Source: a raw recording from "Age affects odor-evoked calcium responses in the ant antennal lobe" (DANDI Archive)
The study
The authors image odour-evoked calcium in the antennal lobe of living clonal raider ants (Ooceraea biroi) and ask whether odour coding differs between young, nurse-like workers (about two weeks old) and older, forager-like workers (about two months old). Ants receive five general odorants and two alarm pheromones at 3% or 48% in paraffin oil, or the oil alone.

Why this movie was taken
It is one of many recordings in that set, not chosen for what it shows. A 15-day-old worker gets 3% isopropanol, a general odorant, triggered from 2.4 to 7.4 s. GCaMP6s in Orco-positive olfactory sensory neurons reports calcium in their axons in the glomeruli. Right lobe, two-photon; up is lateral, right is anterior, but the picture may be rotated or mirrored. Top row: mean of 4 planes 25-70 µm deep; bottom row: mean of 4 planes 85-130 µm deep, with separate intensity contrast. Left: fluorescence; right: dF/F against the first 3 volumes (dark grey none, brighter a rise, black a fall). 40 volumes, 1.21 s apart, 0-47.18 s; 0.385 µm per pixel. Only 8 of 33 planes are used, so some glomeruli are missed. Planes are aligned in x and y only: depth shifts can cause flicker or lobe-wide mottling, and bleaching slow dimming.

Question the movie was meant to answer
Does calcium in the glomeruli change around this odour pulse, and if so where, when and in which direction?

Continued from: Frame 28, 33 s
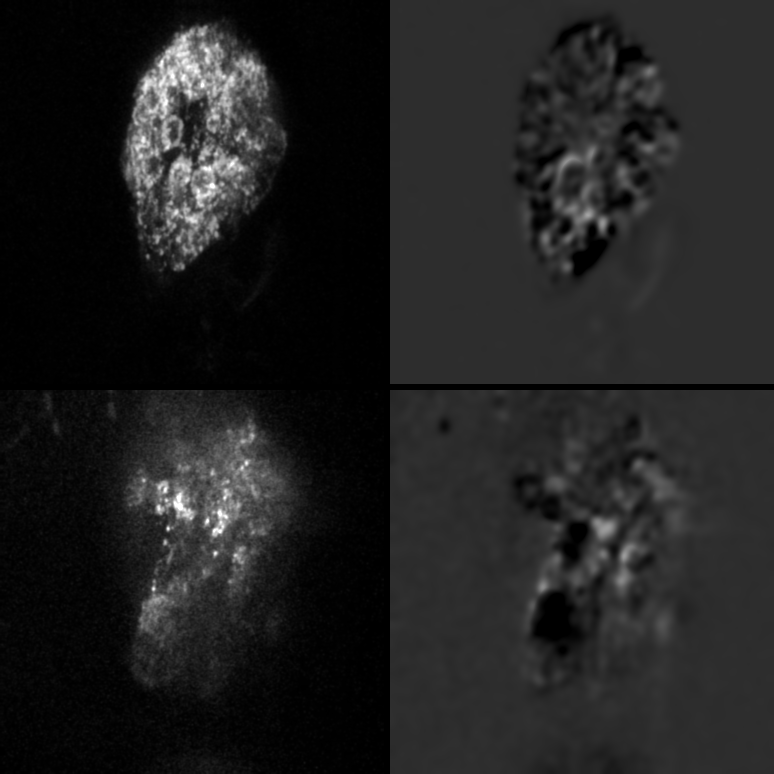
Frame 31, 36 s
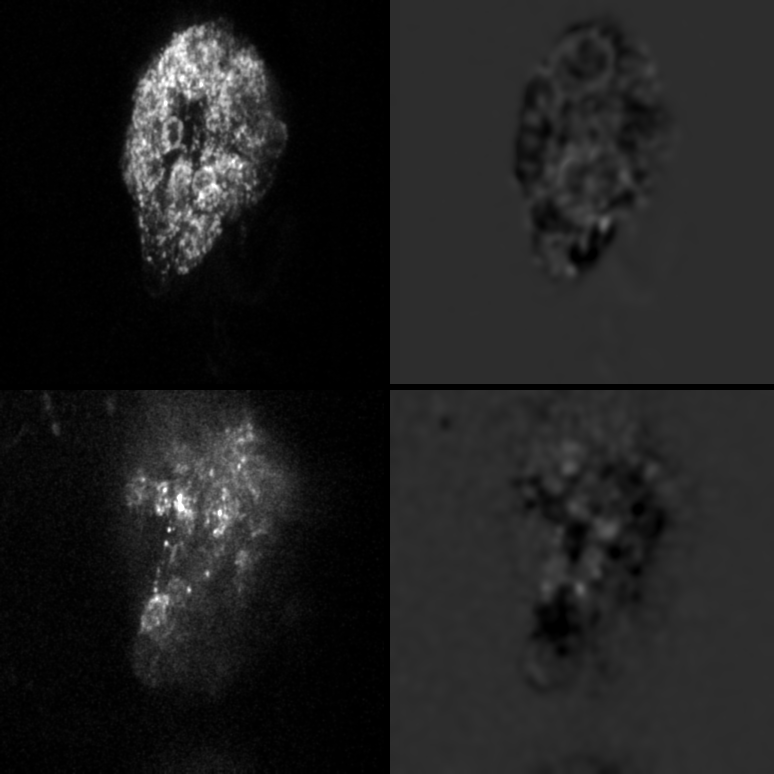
The ant's brain stays displaced until 35 s, then moves most of the way back within one volume, and the sensory axons show no activity separable from that step. While it holds, deep light and black patches barely change, so the shift was sustained rather than a brief twitch. By 36 s the light patches along the strands have mostly faded together, the shallow mottling has flattened and the arc beyond the lobe has nearly gone. Axons clearing calcium would not also restore the lobe's structure.

The deep medial glomerulus weakens from solid black to patchy dark as its rim and dimmer centre return. Bleaching cannot reverse this way, so motion caused at least that part of the loss; lower resting calcium could still contribute to the remainder.

The return is incomplete: the shallow anterior-medial crescent persists, now split by a light streak, and the deep anterior-lateral region has turned dark, much as at 29 s. The shallow posterior margin also looks broadly dim, probably from residual offset or bleaching rather than inhibition nearly 30 s after isopropanol.

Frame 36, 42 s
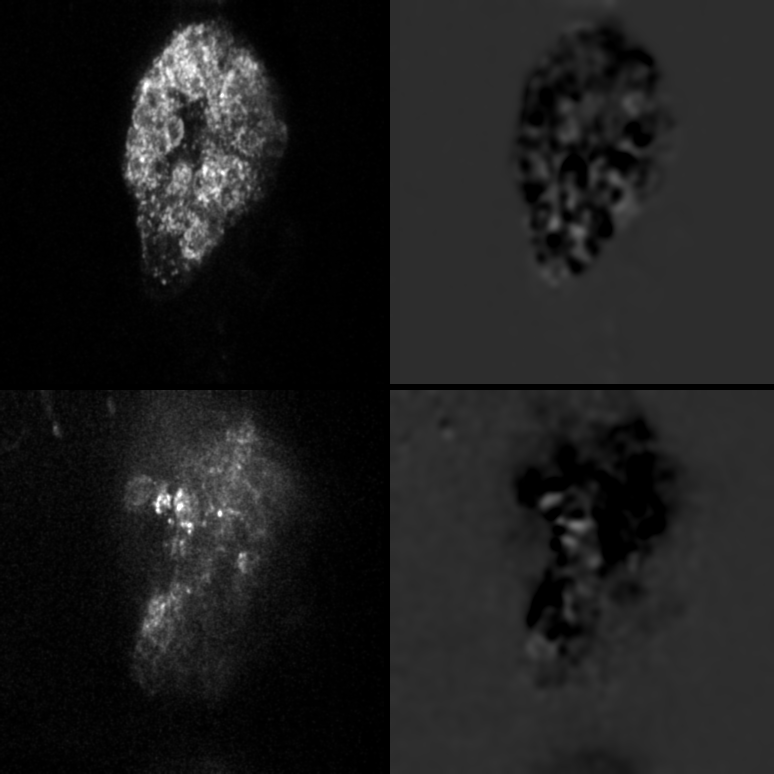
The brain holds near its baseline depth until 41 s, then makes a large displacement about 35 s after isopropanol ended. Before that, the sensory axons show no late calcium rise: the shallow terminals stay nearly flat, while the anterior-medial crescent comes and goes between volumes, as small depth changes would make it do.

At 42 s the deep lateral half turns black within one volume, and the bead-like strand running to the medial glomerulus vanishes. Shallow glomeruli are redrawn amid coarse mottling, and a punctum outside the lobe gains a light-dark pair. Broad deep darkening like that at 7 s therefore recurs without odour, further weakening inhibition as its cause then.

The deep medial glomerulus stayed dark through the calm volumes, so bleaching or lower resting calcium remains possible there. Now its ring is replaced by a punctate, elongated patch with a black posterior edge. It does not yet show the broad lightening of 7-10 s, but the lobe has reached only part of that earlier position, so this volume cannot tell whether motion alone caused that rise.

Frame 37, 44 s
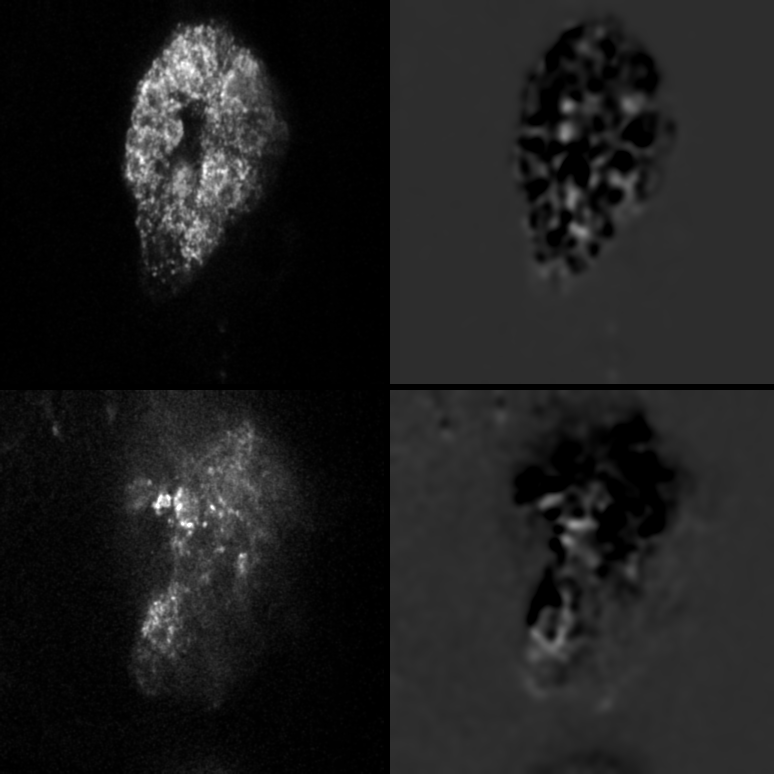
The brain moves farther from its baseline depth about 36 s after isopropanol ended, and this odour-free position now resembles the one at 7 s. In the shallow slab, the ring beside the central gap loses its shape, the gap runs farther medially and dF/F breaks into sharper light and black patches. The deep lateral half stays broadly black, while a second punctum outside the lobe gains a light-dark pair.

The deep medial glomerulus is the informative part: its interior becomes sharp puncta, its medial rim turns light around a dark core, and a black wedge follows its posterior edge. Tissue sliding through the slab explains this better than spontaneous firing, because axons loading calcium would not also redraw their surroundings.

This shift lightens the glomerulus without odour, by a step much like the one at 7 s but from a darker start, which leaves the lightening patchier than before. A small isopropanol response then remains possible, but motion is the likelier main cause of the 7-10 s rise.

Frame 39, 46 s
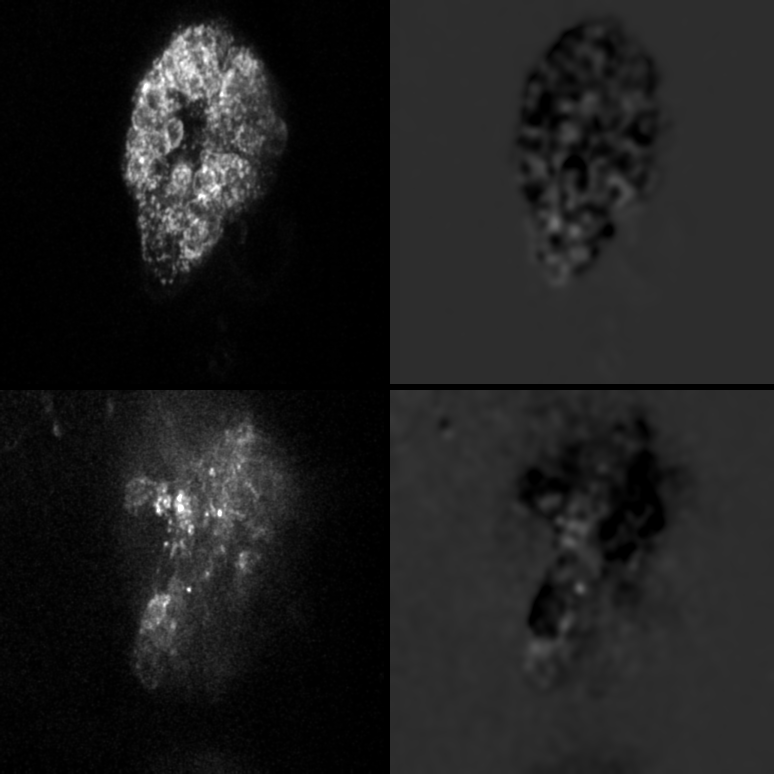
The ant's brain stays displaced until 45 s, then moves much of the way back within one volume, and the sensory axons again give no signal separable from that step. By 46 s the shallow ring beside the central gap and its neighbours have regained crisp rims as the coarse mottling weakens. The deep medial glomerulus loses its sharp puncta and light rim together, and most of it returns to below baseline.

This is the sequence seen from 7 to 11 s: about three seconds of displacement, lightening of that glomerulus, then a one-volume return that abolishes it. Its recurrence without odour makes motion the likelier main cause of the earlier rise, though a small isopropanol response could still lie beneath it.

The return is incomplete. The deep anterior-lateral region stays black, as after the 36 s return, and the shallow terminals remain broadly slightly dim, probably from residual offset plus some bleaching. Nearly 39 s after isopropanol ended, lingering inhibition is an unlikely explanation.

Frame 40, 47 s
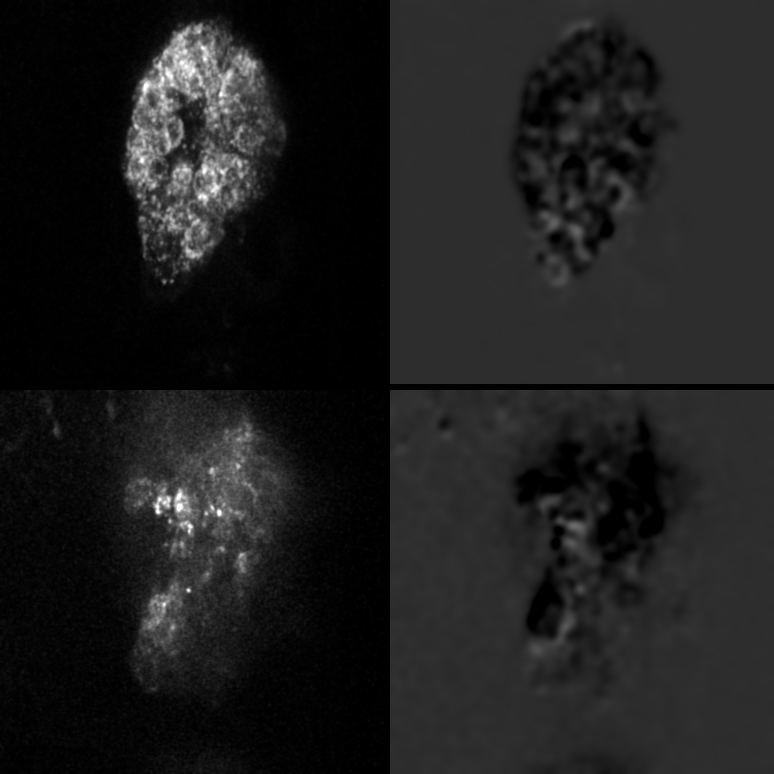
The ant's brain does not finish settling as it did after 11 s. It shifts slightly again, and the recording ends with no sensory-axon activity that can be separated from motion. Along the deep strands, beads darken beside lightening neighbours, and the small posterior glomerulus becomes more solidly black above a light streak. The deep medial glomerulus is black posteriorly with a light anterior rim. Such side-by-side gains and losses fit axon terminals sliding through the slab better than neighbouring neurons being excited and silenced together. Shallow glomeruli keep their outlines but stay mottled and slightly dim, so some bleaching is probably mixed in.

Across the movie, the best sign of a response is the weak, broad rise of the lateral shallow terminals at 5-6 s, which was gone at a similar depth by 11 s. The deep lateral patch at 4 s found only half-strength counterparts without odour and stays ambiguous, while the deep medial rise is mainly motion. In another ant, odours drive projection neurons in particular glomerular clusters [PMC2841603], so an input confined to one part of the lobe is plausible. This trial therefore shows a probable weak lateral response, but motion keeps it from being certain.

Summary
Olfactory sensory neurons carry odour information from the antenna to the antennal lobe, where their axons end in glomeruli. If isopropanol opens their Orco-containing receptors, the neurons fire, calcium enters the terminals and GCaMP6s brightens. Here resting terminals packed the shallow lobe, many forming rims around dimmer cores; labelling was sparser at depth. The lobe kept moving through the imaged slabs, probably because the ant moved. During the pulse (2.4-7.4 s), lateral shallow terminals brightened by about 10% at 5-6 s and were back near baseline by 11 s. A deep lateral patch lit up at 4 s but had nearly gone by 6 s; it lightened again at 17-21 s, only about half as strongly. The deep medial glomerulus lightened from 7 to 10 s, then lost that rise in one volume as the lobe's structure returned, and lightened again, more patchily, at 44-45 s. Calmer spells near 13, 16 and 23-28 s showed no lingering rise. Darkening grew later, strongest in the deep slab, probably from depth offset plus some bleaching.

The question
The movie answers partly. Calcium probably rose weakly and broadly in lateral shallow glomeruli from about 5 to at least 6 s, during isopropanol. At 5 s the lobe was near its baseline depth, and at 11 s, close to the 6 s depth, the lateral terminals were about 10% dimmer against 4% medially. A second isopropanol trial in this ant brightened the same region at 5-7 s, and two other ants showed a lateral rise at 5-8 s. An ethanol trial in this ant also did so, so the signal need not be specific to isopropanol. Its end is hidden by the displacement at 7 s. The deep lateral patch at 4 s is ambiguous: motion reproduced it only partly. The deep medial rise is better explained by tissue sliding through the slab, because neighbouring structure was redrawn with it and a similar change recurred at 44-45 s. No drop could be assigned to inhibition. A strong, sustained response is unlikely in the sampled planes, and without an oil-only trial a response to the air flow or oil cannot be excluded.

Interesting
1. The lobe revisits similar positions: 6 s resembles 11 and 46-47 s, and 7-10 s resembles 44-45 s. This could reflect a repeated body movement, such as muscle contraction or gut or haemolymph pumping. I am fairly sure of the recurrence, not of its cause or any link to odour. Filming the body while tracking a calcium-insensitive marker, with oil-only trials, would test this.

2. The deep medial glomerulus stays mostly below baseline from 13 to 41 s, even in calm spells, and dims similarly in this ant's ethanol and second isopropanol trials. Its axons could have lowered resting calcium after odour, but depth offset or bleaching is likelier (low confidence in biology). Motion-corrected full volumes, repeated with and without odour, would separate these.

3. Several glomeruli have bright rims and dim cores, while others look filled. Some may confine sensory axons to the cortex, leaving the core to other neurites. I am moderately sure of the rims, but slab depth can alter them. High-resolution stacks with synaptic and projection-neuron labels would test this.

